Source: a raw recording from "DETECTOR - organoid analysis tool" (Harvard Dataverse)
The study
The authors test prime editing of CFTR mutations in cells from people with cystic fibrosis, including organoids. CFTR function is assessed with the forskolin-induced swelling assay: forskolin raises cAMP, which opens CFTR channels if functional ones are present, and fluid then moves into the lumen. DETECTOR is their machine-learning tool for analysing organoid responses.

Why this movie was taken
It is one of three complete example series (positions s09, s10 and s11) supplied with the tool; it was not picked to show a particular outcome. It shows living organoids of donor line 426-CF, CFTR mutation L227R, experiment 151, position s11; intestinal or rectal origin is inferred from the assay. Whether this well was edited, given CFTR modulators or was a control is not recorded. Single-panel greyscale low-magnification brightfield, no fluorescent marker, 512 x 512 pixels, pixel size unknown. There are 13 frames, 10 min apart, 0 to 120 min, with forskolin (dose unknown) added at about 0 min; times come from the assay scheme, not frame timestamps. Contrast is fixed; there is no registration or illumination correction.

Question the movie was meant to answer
How, if at all, do the organoids in this well respond over 2 h after forskolin, and do they respond alike?

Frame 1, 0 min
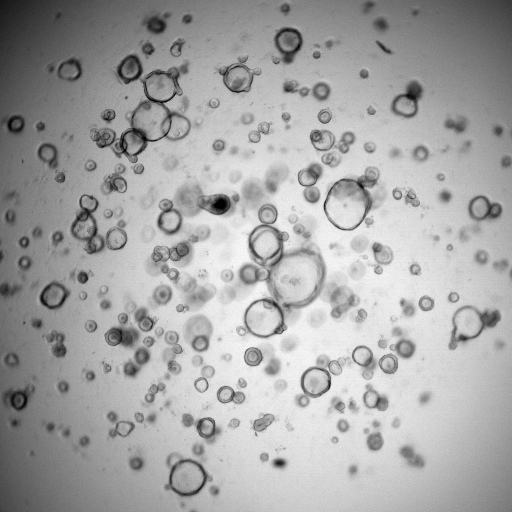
These are living epithelial organoids, probably intestinal or rectal, each a closed shell of polarised cells around a fluid-filled lumen. In such organoids the apical membrane, where CFTR sits, normally faces inward. Forskolin activates adenylyl cyclase, and the rising cAMP drives PKA to phosphorylate CFTR, opening it if it is functional and at the surface. Chloride and bicarbonate then enter the lumen, sodium and water follow, and tight junctions hold the fluid in so the organoid inflates. L227R is known to impair CFTR severely, so swelling would suggest restored or residual function; this well's treatment is unrecorded.

At this baseline the population is already mixed. Many organoids are small, with thick walls around a narrow lumen, whereas a minority are large cysts whose thin walls enclose wide, clear lumens. Some cysts carry small buds or touching neighbours, and a few bodies are dense and dark, probably from packed or dying cells. The large lumens formed before forskolin could act, so they may reflect earlier CFTR-dependent secretion, but other ion transport, age or cyst-like growth could produce them too. Size alone therefore does not identify functional CFTR; the test is how much each organoid enlarges from here. Organoids lying at other depths are blurred, making their walls hard to judge.

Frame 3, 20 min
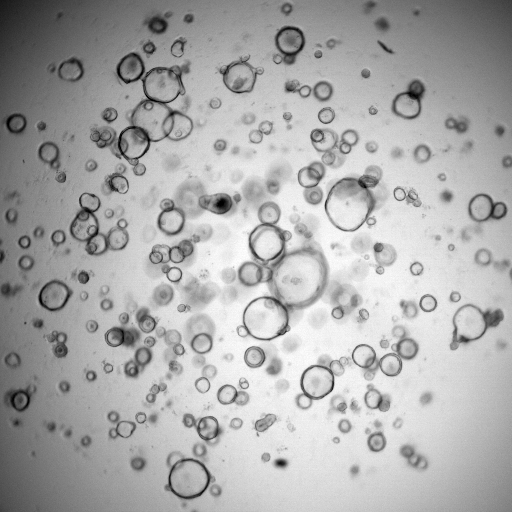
Many organoids are now taking up fluid into their lumens, so the epithelium has begun to swell within 20 minutes of forskolin. The cyst below the central giant gains roughly 15% in diameter, about half of it already by 10 min, and several medium organoids do likewise, while some of the smallest widen by a quarter or more as clear lumens open within thick walls. Proliferation is far too slow for this. The likely cause is cAMP-driven apical anion secretion with water following, the sealed shell stretching as fluid collects.

The response is uneven. The widest cysts gain only about 5%, and a few tiny compact organoids do not measurably enlarge. The dense body's outline does not grow either, yet its dark core has shrunk by about a third, so packed luminal material may be loosening or dissolving. Responders may carry more functional CFTR, but lumen geometry and wall stiffness could also set the difference. Early swelling fits some working CFTR, whether rescued or residual, although without a control well the movie cannot prove that CFTR is the channel. A slight focus shift sharpens some outlines, so small gains are uncertain.

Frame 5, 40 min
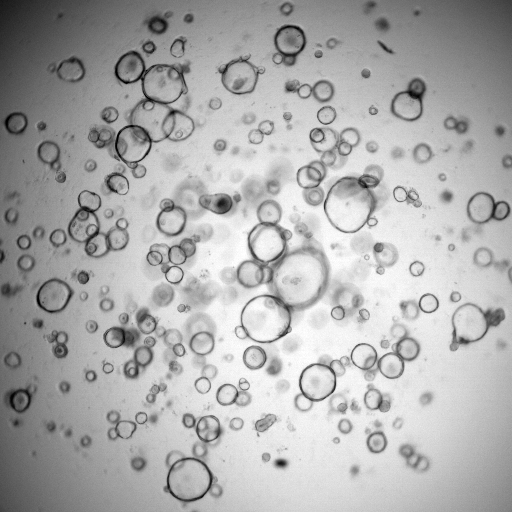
Fluid secretion continues without an obvious plateau, and the epithelial shells keep stretching around their growing lumens. The cyst below the central giant widens by roughly another 10%, spread over both 10-minute steps. That is a smaller proportional gain than before, but if the cyst is near-spherical, it adds about as much volume as in the first 20 minutes. This fits a fixed number of cells secreting at a sustained rate, probably with cAMP still holding apical channels open and tight junctions retaining the fluid.

The responses remain unequal. A medium cyst in the upper-left cluster gains about 15%, while the central giant hardly changes. A small thick-walled organoid below the main cyst widens by just over 10%, keeping pace with its much wider neighbour, so neither starting size nor a thick wall alone sets the response; channel activity, leakiness or wall mechanics probably differ too. The dense body still does not enlarge, but its dark core keeps shrinking, to about half its starting area, which suggests its contents are changing without net filling. No organoid visibly bursts or collapses.

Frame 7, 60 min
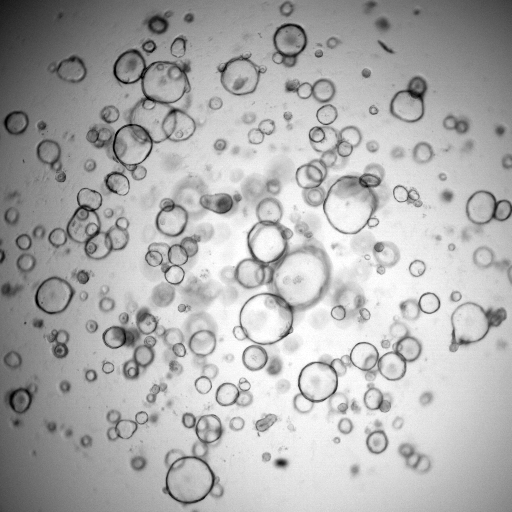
The responding organoids are still pumping fluid inward at one hour, with little sign that secretion is slowing. The cyst below the central giant widens by another 7-8%, spread over both 10-minute steps. If it is near-spherical, the volume gained is close to that of each earlier interval, so its shrinking percentage gain mostly reflects a larger sphere rather than failing transport. The isolated cyst at the lower edge of the field and the one in the upper-left cluster gain a similar or slightly larger fraction. Their outlines stay smooth and unbroken, so tight junctions are probably still holding the fluid in while the cells stretch.

The small thick-walled organoid below the main cyst widens by 7-10%, again at least matching the main cyst, so its thick wall has not held back filling. The central giant still barely changes, perhaps because of leak or weak secretion, though its blurred wall makes this uncertain. The dense body's core loses about half of its remaining very dark area while its outline neither grows nor loses sharpness. Defocus is therefore a weak explanation; packed luminal material is more likely dispersing or hydrating without net filling.

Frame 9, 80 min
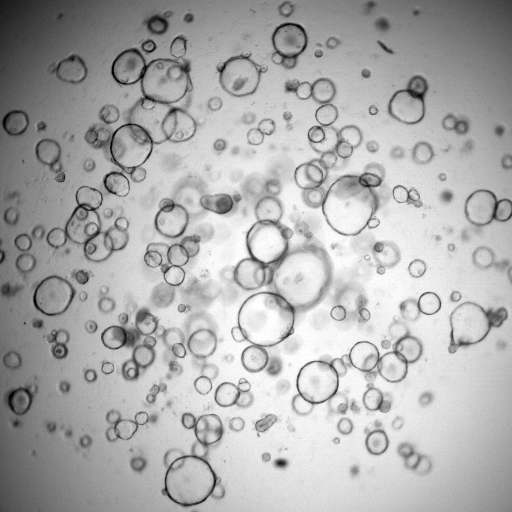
The responding organoids keep secreting into their lumens past the first hour, with still no clear plateau. The cyst below the central giant widens by about another 5-6% over the two steps. If it is near-spherical, it has gained nearly as much volume as in the previous interval, so anion transport is probably still driving water inward faster than it leaks back. Adding up the gains since baseline, its volume has roughly tripled and its surface doubled. A shell with few new cells could cover that area only by flattening or unfolding its epithelium.

The thick-walled organoid beneath it gains about 7%, the upper-left cyst about 8% and the lower-edge cyst 5-6%. Most small organoids also keep widening, typically by 5-10%, so the response is not confined to the conspicuous cysts. A minority of tiny or compact bodies and the central giant hardly enlarge. The dense body does not grow, and the last of the marked clearing of its core takes place in this interval. Neighbours sharing the same bath therefore still differ, which points to differences between organoids rather than in forskolin exposure.

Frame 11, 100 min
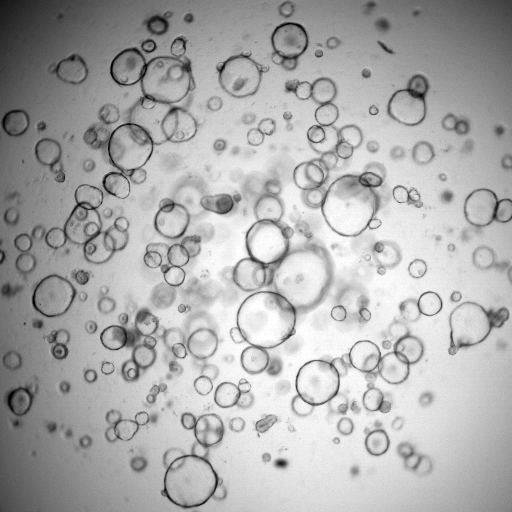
The main responding organoids are still filling steadily at 100 minutes, with no plateau. The cyst below the central giant widens by about 5% over the two steps. If it is near-spherical, that is nearly the same volume as in the preceding intervals. Because surface area has grown meanwhile, the inflow per unit of epithelial area has probably fallen, as expected if a roughly fixed set of channels and pumps is spread over a stretching sheet.

The lower-edge cyst gains about 5%, the upper-left cyst about 6-7%, and the thick-walled organoid below the main cyst about 6%. Their smooth, unbroken outlines suggest that the tight junctions and surrounding gel still tolerate the filling pressure. A few small organoids that swelled strongly earlier have now stopped widening, so secretion and loss may already balance in them. The central giant remains nearly static and the dense body unchanged.

A small organoid near the upper edge becomes about 10% shorter in the last frame. It may have leaked or contracted, but the swelling cyst just below has come up against it and could be pressing on it, and tilt or focus could look similar. The responses therefore remain graded rather than uniform.

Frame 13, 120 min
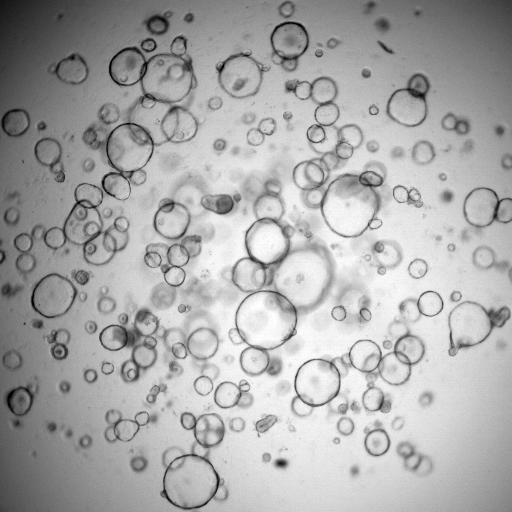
Most responding organoids are still secreting into their lumens at the end of the two-hour assay, without reaching a plateau. The cyst below the central giant widens by another 4-5%, spread over both steps. If it is near-spherical, it now holds nearly four times its starting volume, added at a roughly constant rate. Net inflow has therefore probably been limited by transport capacity, with little sign of growing leak or mechanical resistance.

The upper-left, lower-edge and small thick-walled organoids also gain about 4-5%, with intact outlines. A few small organoids that filled early stay at a fixed size, so a plateau has been reached in them though not in the population. The dense body does not enlarge, and any gain in the central giant is too small to trust because its wall is out of focus, so its earlier label as a weak responder is tentative. The small upper-edge organoid partly regains its height, which argues against progressive collapse and suits a passing deformation or tilt.

This well shows sustained, graded swelling. Functional CFTR, rescued or residual, is the likely cause, but the movie alone cannot establish editing, modulator treatment or CFTR dependence.

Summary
In these organoids, a sealed, polarised epithelium surrounds a lumen, and tight junctions retain the fluid its cells secrete. Forskolin raises cAMP, which opens any functional apical CFTR; anions enter the lumen and water follows.

At 0 min, thick-walled small organoids and wide cysts already coexisted. By 20 min many were filling, with no detectable lag in most at 10-minute sampling. The cyst below the central giant widened by about 30% by 40 min, 40% by 60 min and 60% by 120 min. If it is near-spherical, its volume rose roughly fourfold at a nearly steady rate. This suggests sustained transport with little growing leak, while the shell stretched or unfolded.

The upper-left cyst widened by about 80%, and several small thick-walled organoids roughly doubled in diameter, the largest proportional gains in the well. The small thick-walled organoid below the main cyst kept pace with it throughout and also ended about 60% wider. Some tiny or dense bodies hardly grew. No measured responder visibly burst.

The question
Most measurable organoids swell, but they do not respond alike. The main responders enlarge through 120 min, without a shared plateau, although a few small organoids stop widening from about 80 min. Diameter gains range from almost none, through about 25% in the large cyst to the upper right of the central giant and 50-60% in many medium cysts, to roughly a doubling in the strongest small responders.

The movie answers whether they swell clearly, and whether they swell alike clearly in direction but only partly in numbers, because blurred organoids, including the central giant, cannot be ranked reliably. It does not reveal the cause. Functional CFTR, rescued or residual, is likely, but neither CFTR dependence nor editing is established without a matched untreated well or CFTR inhibitor. The two companion wells, s09 and s10, also swell and have equally unrecorded treatment, so they cannot serve as negative controls.

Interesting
First, a small bud on a cyst near the upper edge flattens into the main wall between 0 and 120 min, and double contours on some cysts smooth out. The rounded bodies attached to the same cyst persist, drawn against its expanding wall, so they are probably separate neighbours or closed buds. Folded epithelium may supply some surface for expansion. I am fairly sure of these shape changes, less of the mechanism; membrane-labelled 3D imaging would test it.

Second, proportional gain is often greatest in small organoids and least in the widest cysts, yet size alone does not predict it: the small thick-walled organoid and the main cyst, about twice as wide, gain about equally, while some tiny bodies stay inert. Steady secretion over a given area inflates a small sphere proportionally faster, but secretory capacity per cell, leak or wall stiffness probably also differ. I am fairly sure of the comparison, unsure of the cause. Tracking many organoids with CFTR inhibition, luminal pressure measurement and single-organoid genotyping would test this.

Third, the dense body's dark core shrinks steadily over the first 80 min, then holds, while its outline does not grow. Packed luminal material may hydrate or disperse without net filling. The clearing is clear and its outline stays sharp, so focus alone is unlikely; the mechanism is a guess. Z-stacks with mucin and dead-cell dyes would help.

